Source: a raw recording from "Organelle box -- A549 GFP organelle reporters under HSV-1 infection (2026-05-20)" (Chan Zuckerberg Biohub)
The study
Live A549 human lung adenocarcinoma cells, each well carrying one GFP-tagged organelle marker, are left uninfected or given mCherry-tagged herpes simplex virus 1 (HSV-1) at MOI 3, and imaged on a spinning-disk confocal every 3 h.

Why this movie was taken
It is one of 15 infected fields with this marker (9 uninfected control fields come from well A3); the collection records organelles with and without the virus. Nobody chose this field for what it shows. Top left: GFP-tagged LAMP1, a lysosome marker (maximum projection, perhaps not the cells' whole depth). Top right: label-free phase, reconstructed from brightfield, one plane. Bottom left: viral mCherry, which fills infected cells, one plane. Bottom right: Hoechst (DNA), one plane. There are 8 frames, at 0 to 21 h after virus was added; 0.349 µm per pixel. Fluorescence is reduced in size, with fixed contrast and gamma 0.7; the brightest parts can saturate. Bleaching, drift and focus are not corrected. Cells can move, divide or detach unseen between frames. Fields of one well may overlap and are not independent replicates.

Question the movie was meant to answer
Do the LAMP1 signal, the cells' shape, the viral mCherry and the nuclei change after virus is added, and if so when and in which cells?

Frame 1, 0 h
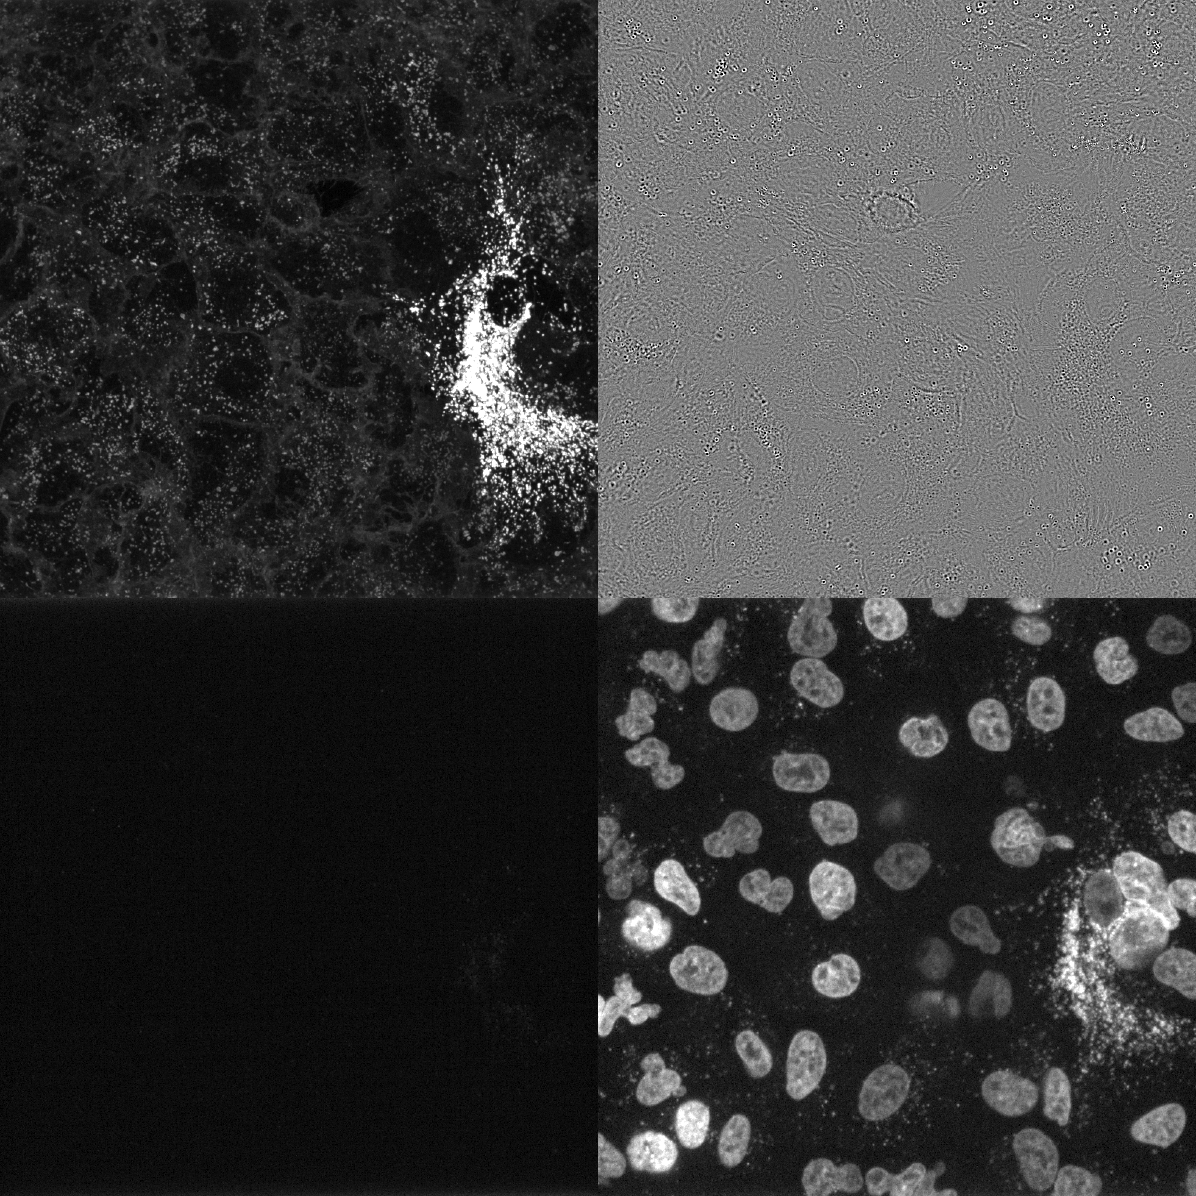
These A549 cells form a flat, nearly confluent epithelial sheet whose lysosomes carry GFP-tagged LAMP1, a glycoprotein of the lysosomal membrane. Lysosomes receive endocytic and autophagic cargo, degrade it, and move along microtubules. HSV-1 will bring its capsids to nuclear pores, then express its genes and replicate its DNA inside the nucleus. At MOI 3, random delivery predicts about 95% of cells receiving an infectious particle, so the experiment asks how lysosomes, cell shape and chromatin fare once viral expression, reported by mCherry, begins.

At 0 h the cells look uninfected. Most hold small, scattered LAMP1 puncta, and faint cell outlines suggest some LAMP1 at the plasma membrane. Phase shows spread cells with only one more sharply contoured, perhaps rounded. Nuclei have textured chromatin with dark, nucleolus-like gaps; several are already lobed, so lobing alone cannot later be blamed on virus.

One very large cell, or a tight group around clustered nuclei, is packed with intensely LAMP1-positive vesicles. Puncta there also appear in the Hoechst channel and barely in the mCherry channel, so they probably reflect autofluorescent lysosomal material such as lipofuscin, dye trapped in lysosomes, or bleed-through, rather than viral expression. This unusual lysosomal load precedes any infection effect.

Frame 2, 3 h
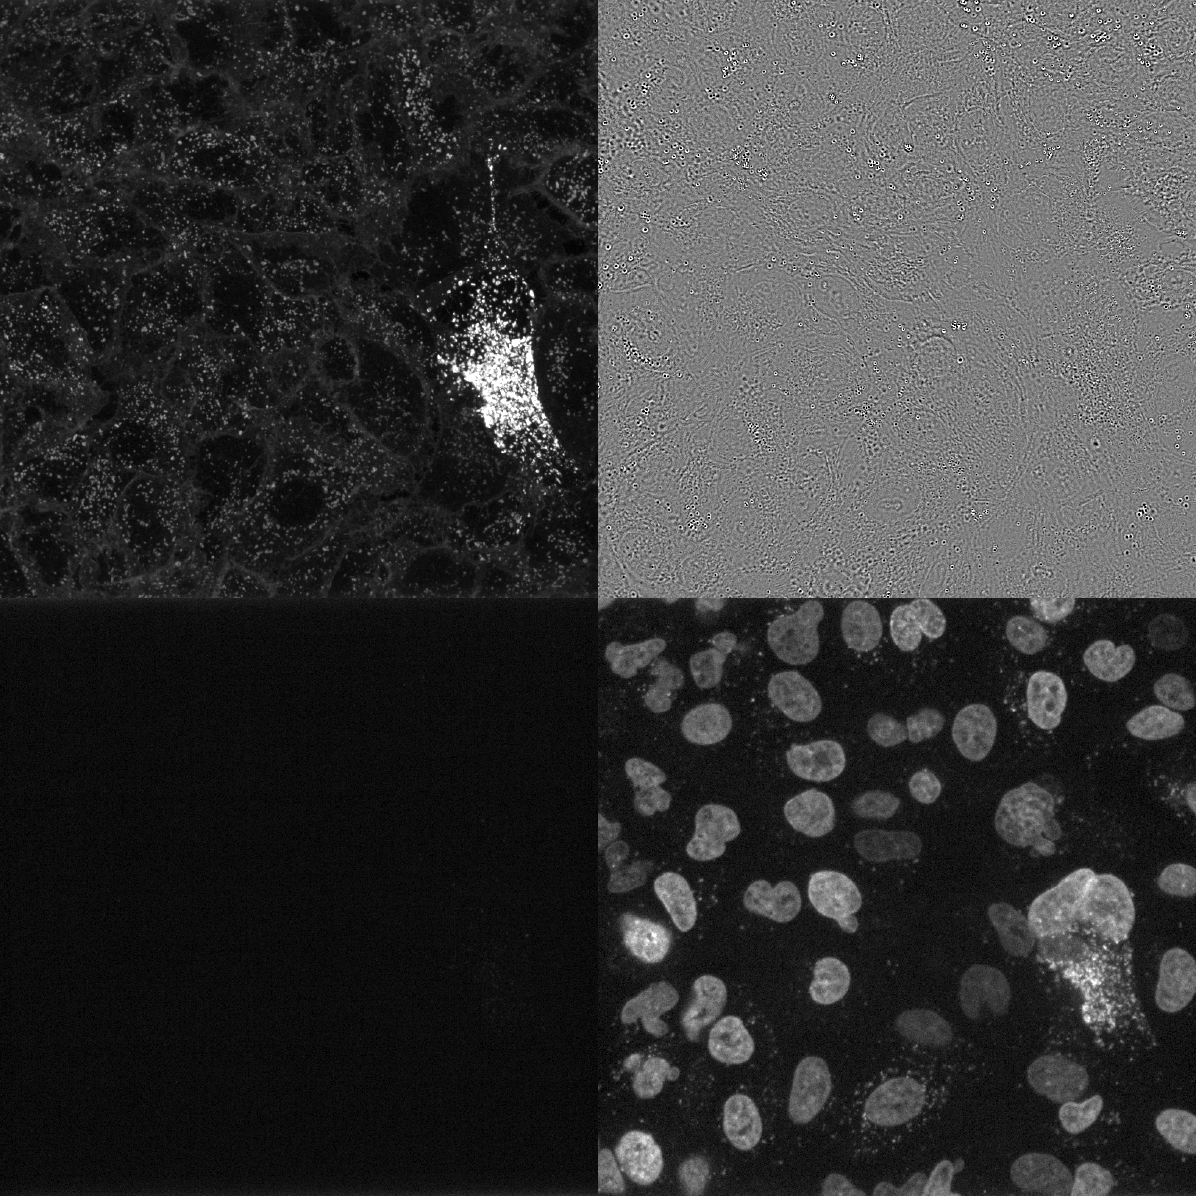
By 3 h, no cell shows viral mCherry. HSV-1 can deliver genomes and begin immediate-early transcription within this time, but reporter synthesis and fluorophore maturation lag, so infection may be underway unseen.

The lysosome-rich cell made the largest change: it drew in its broad, vesicle-filled extension and packed its LAMP1-positive vesicles into a compact wedge beside two large, abutting nuclei. The bright LAMP1 signal in its neighbourhood fell by about half, probably because vesicles are stacked, saturate, or have left the projected depth or the field, since nothing shows them being destroyed. A thin process lined with puncta remains, probably a retraction fibre left as the cell moved. The tighter outline favours a single giant cell with at least two nuclei. Actomyosin contraction during migration could explain this without virus.

Elsewhere, lysosomes remain small and scattered, and nuclei keep their shape and texture. Hoechst is dimmer, but it also dims over these hours in uninfected fields, so this is not a viral effect on its own. The rounded cell has gone from its site, where in-focus nuclei now lie. Its DNA was only a blur at 0 h, with no condensed chromosomes to support mitosis, and the ring-shaped outline now visible about 50 µm away may be a different cell. I see no clear virus-induced change yet.

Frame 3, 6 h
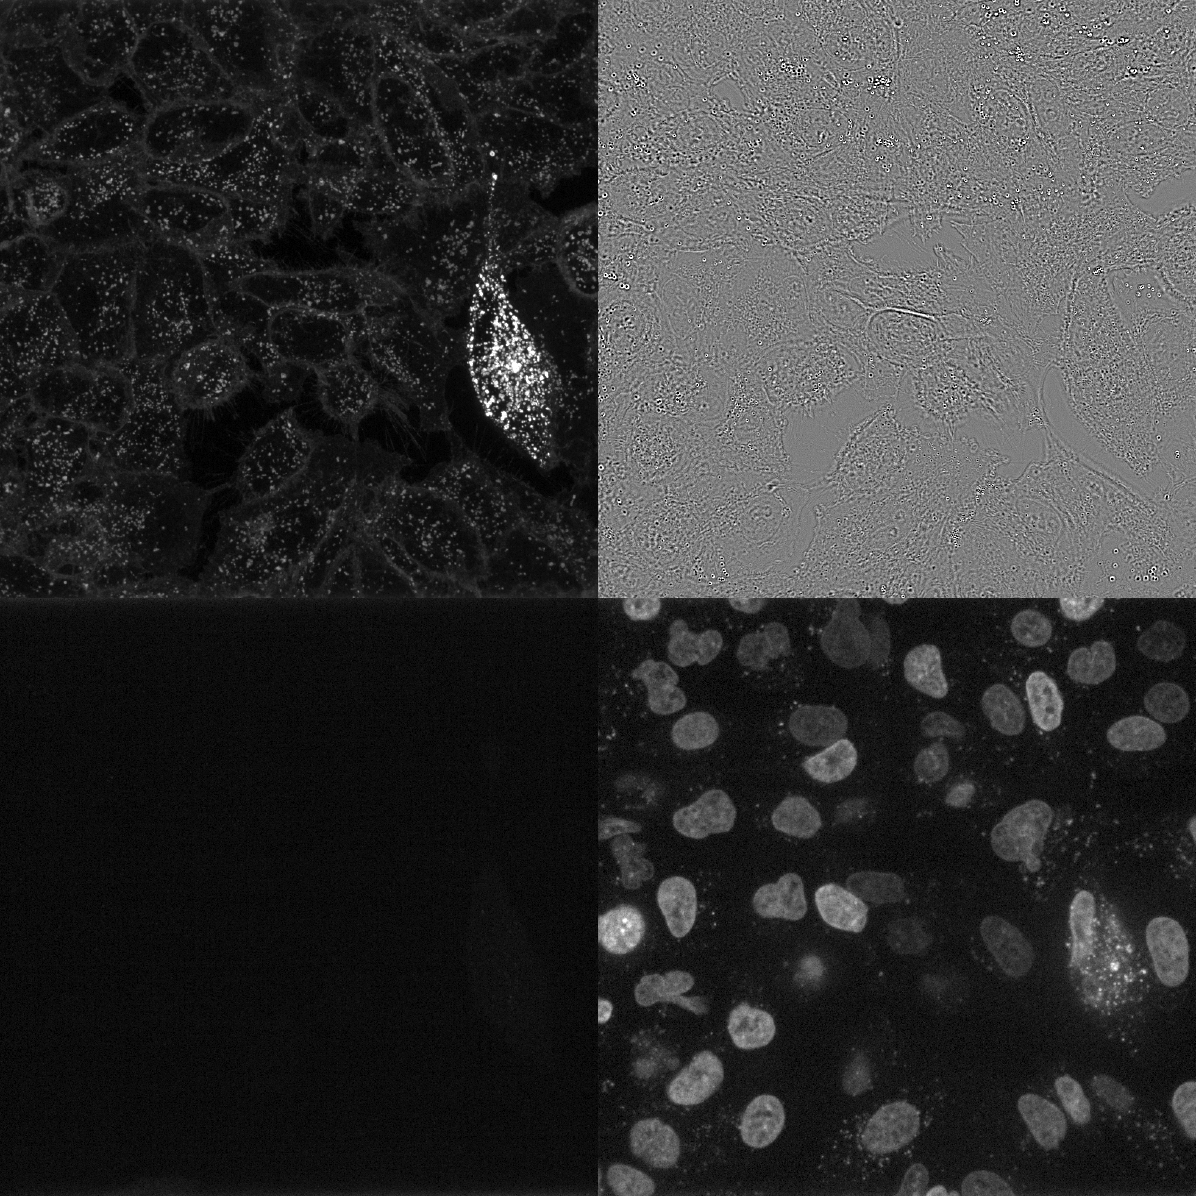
The epithelial sheet is now starting to come apart: cells have pulled away from their neighbours, opening bare gaps over about 3% of the field, in the centre and around the lysosome-rich cell. Thin LAMP1-outlined fibres spanning the gap edges are probably retraction fibres, left where adhesions held while actomyosin shortened the cell body. Several nuclei beside the gaps are blurred, as expected if thickening cells lift them out of the imaged plane. HSV-1 is known to remodel F-actin through its kinase US3 (PMC13431605), so early cytopathic change is likely. Over these same hours three uninfected fields closed their gaps instead of opening them, which argues against imaging stress, although those fields started sparser than this one.

The lysosome-rich cell has narrowed into a spindle, its vesicles now spread through the body. A very faint, diffuse mCherry haze fills its outline and is probably the first viral expression: it appears while the cell's LAMP1 signal is falling, so GFP bleed-through should have weakened rather than grown, and unlike the 0 h signal it is not confined to puncta. Only one elongated nucleus is clear there, so its number of nuclei is unresolved. Elsewhere lysosomes stay scattered and most in-focus nuclei stay textured.

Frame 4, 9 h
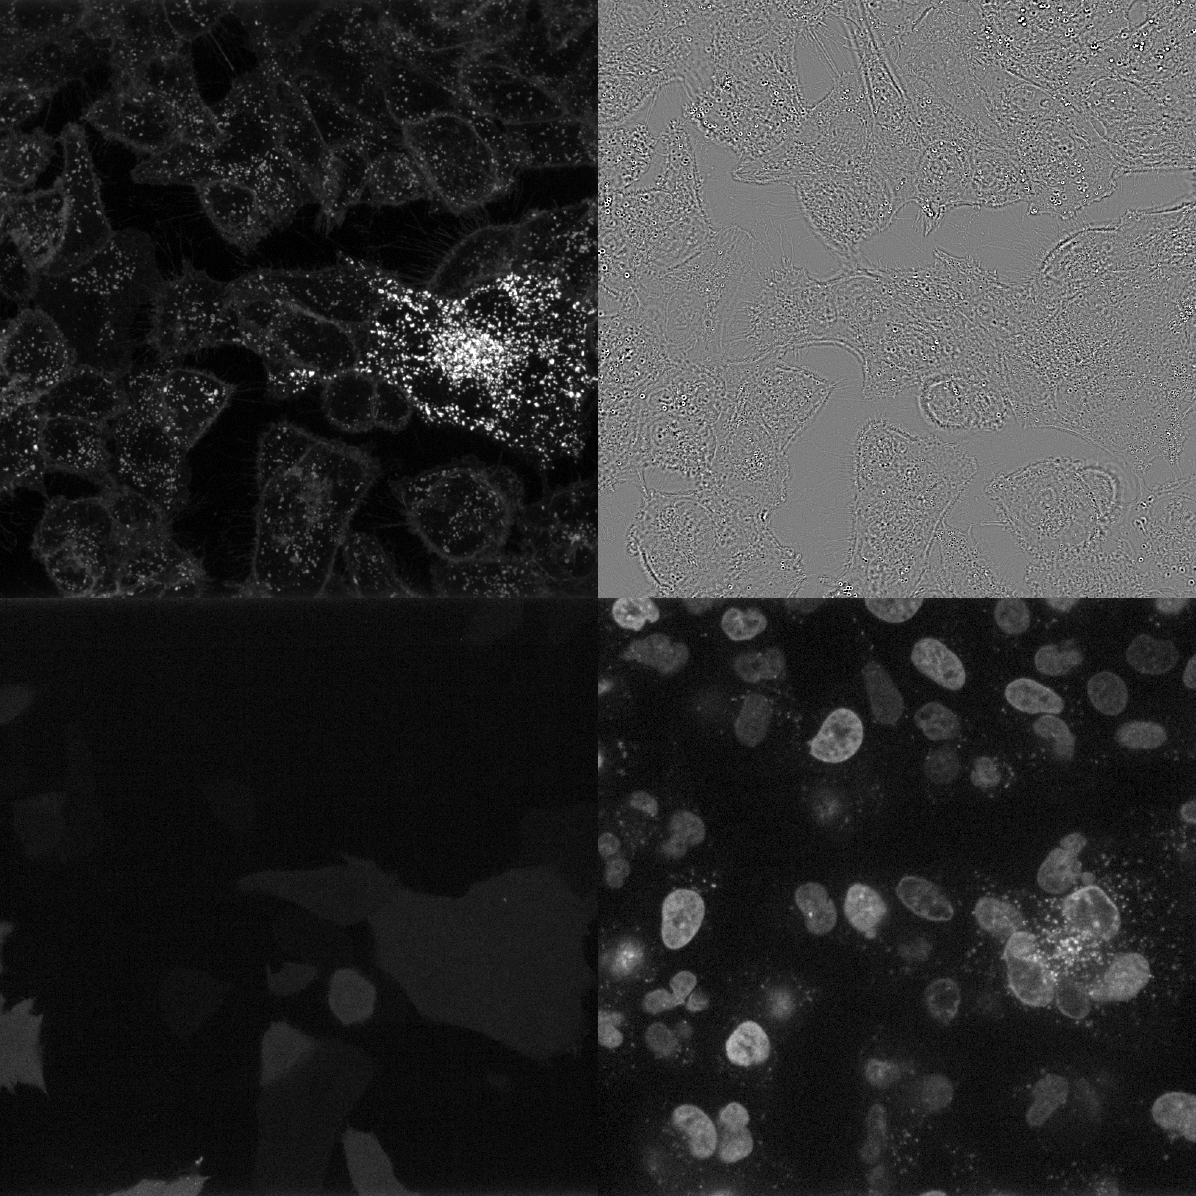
Viral expression is now clear but uneven. mCherry fills the lysosome-rich territory, an elongated neighbour, a small rounded cell and several cells along the lower and left edges, supporting the 6 h haze as early expression; a few others carry only a trace. Some in-focus nuclei, in the territory and in neighbouring cells, now have Hoechst-bright rims and dim interiors, as when replication compartments push host chromatin outward.

The lysosome-rich cell's narrow body has become a broad territory with nearly even mCherry, where five or six nuclei ring a central LAMP1-positive cluster. Two histories fit. HSV-1 glycoproteins gB, gD and gH/gL can fuse plasma membranes, so it may have fused with neighbours into a syncytium. But it already had clustered nuclei and a larger lysosome-rich area at 0 h, so a giant multinucleate cell may simply have contracted and respread. The even mCherry fits one shared cytoplasm but does not separate these. Vesicles gathering near the nuclei fit other HSV-1 work, in which lysosomes move juxtanuclearly early in infection (PMC7948757). The territory's bright LAMP1 signal nearly doubled from 6 h but stayed below its 0 h level, so previously stacked or out-of-depth vesicles have probably come back into view; new lysosomes are not needed.

Gaps have merged into wide bare channels covering about a tenth of the field. Cells farther above remain largely mCherry-negative, with textured nuclei and scattered lysosomes.

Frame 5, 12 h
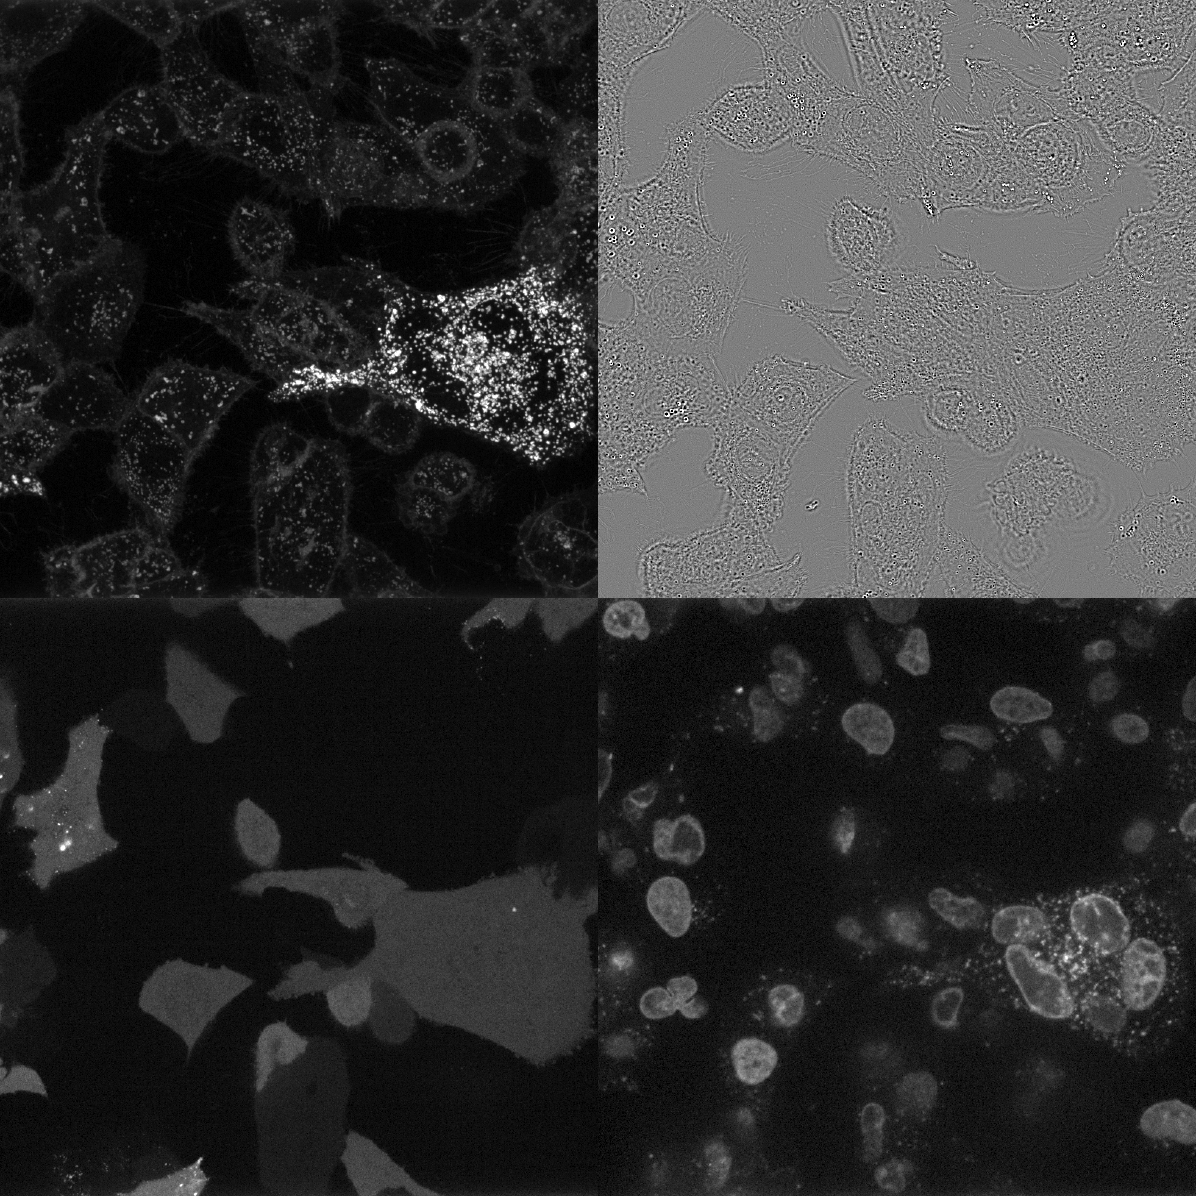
Late viral protein accumulation is now under way: cells that carried only a trace of mCherry at 9 h have brightened strongly, and positive cells now appear in the upper sheet too. This stagger fits unequal virus doses or different starts of expression. One left-hand cell also holds bright mCherry puncta. They do not coincide with its LAMP1 puncta, so protein aggregates or assembly sites are more likely than reporter taken into lysosomes, although LAMP1 is a projection and mCherry one plane.

In the multinucleate territory, nuclei have become smoother, with clear Hoechst-bright rims and dim interiors, as expected if replication compartments keep expanding. Its LAMP1 vesicles have loosened from the central cluster toward the cell edge and along a tapering process. Gathering near the nucleus followed by late dispersal has been described for endocytic compartments in HSV-1 infection (PMC7948757), and ICP0 can dismantle microtubules (PMC2882321), so a viral effect on their tracks is plausible. Few bright vesicles enter the mCherry-positive elongated neighbour, so those two cells have probably not mixed contents.

Adhesion keeps failing: channels have widened to about a fifth of the field, an mCherry-positive cell has separated and shrunk, and a lower cell has contracted and become irregular. That lower cell shows no mCherry, but its blurred nucleus suggests it lies outside the imaged plane.

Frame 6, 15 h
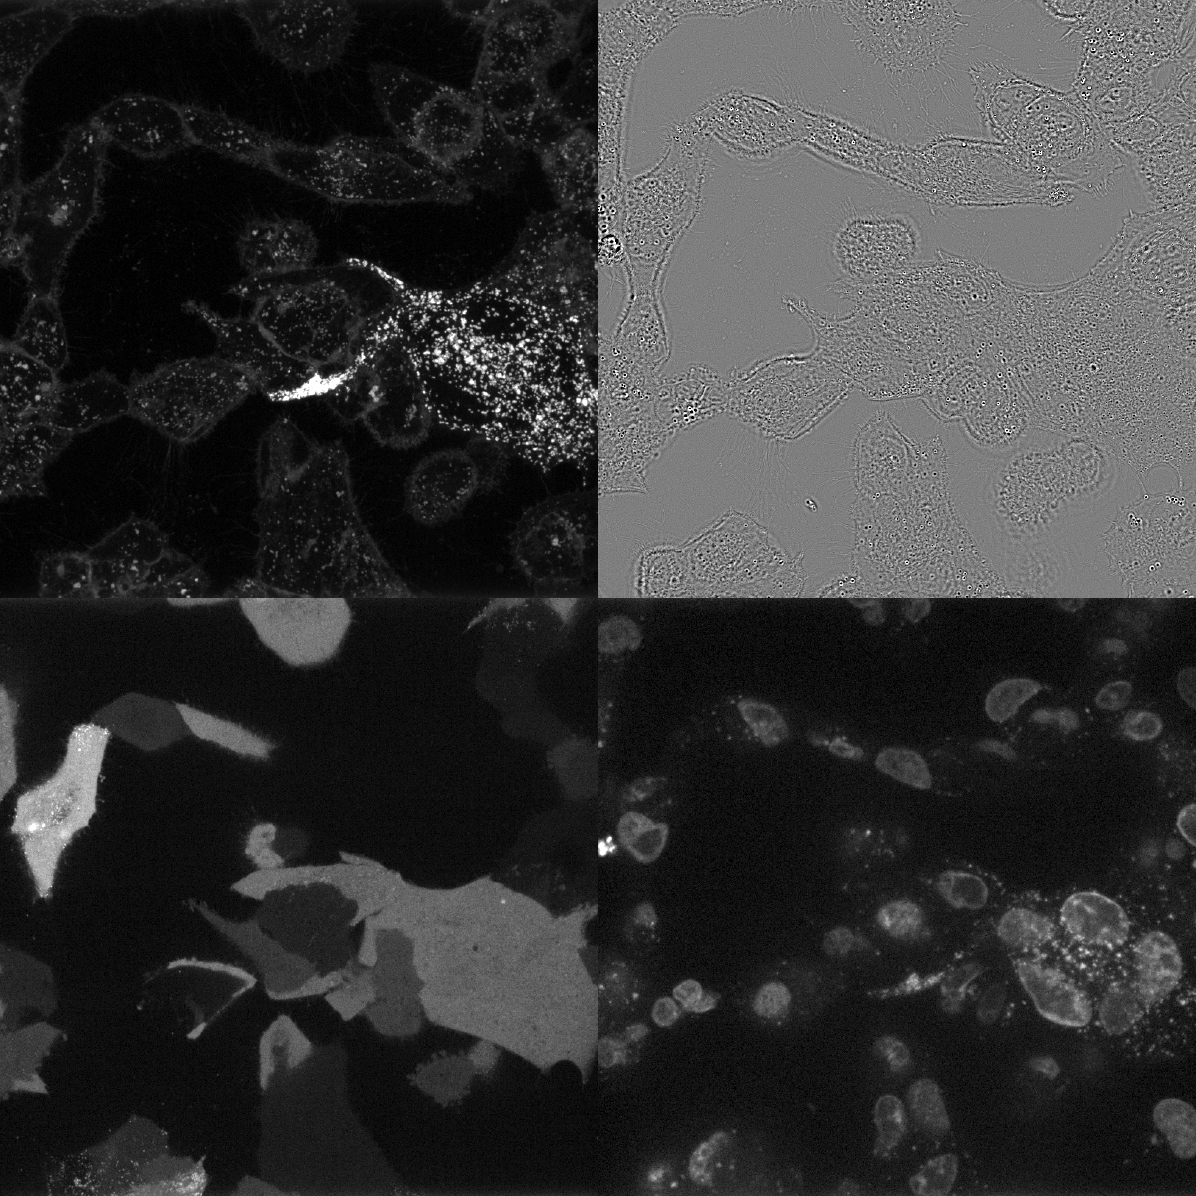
Adhesion and spreading keep failing while viral protein accumulates. The upper sheet has drawn into a narrow chain of cells between larger bare areas, and mCherry has brightened in the left-hand cell, the multinucleate territory and an upper cell that is now more compact. Chain neighbours range from bright to undetectable mCherry, so shape change does not track reporter level cell by cell. At the left edge a small, dense body with condensed, intensely Hoechst-positive fragments has appeared, probably a dying cell or its remains.

The territory's LAMP1 vesicles have spread farther from the central cluster and crowded into two tapering arms, with Hoechst puncta accompanying them into the lower one. One arm now follows the elongated neighbour, whose mCherry appears continuous with the territory. That weakens my 12 h view that their contents were separate: they may have fused, or an arm may overlap it. Dimmer cells between the arms keep sharp mCherry borders, so they have probably not fused. In ordinary cells LAMP1 puncta are now coarser, with a mean area near 2.9 µm² against 1.6 µm² at 0 h; uninfected fields show no such coarsening, so lysosome swelling, fusion or clustering with infection is likely.

One previously filled cell now shows only an mCherry rim around a dark area. The round, textured nucleus there resembles that of the mCherry-negative cell lying just below it at 12 h, so the positive cell is probably draped around that neighbour; reporter loss alone would not easily spare the rim.

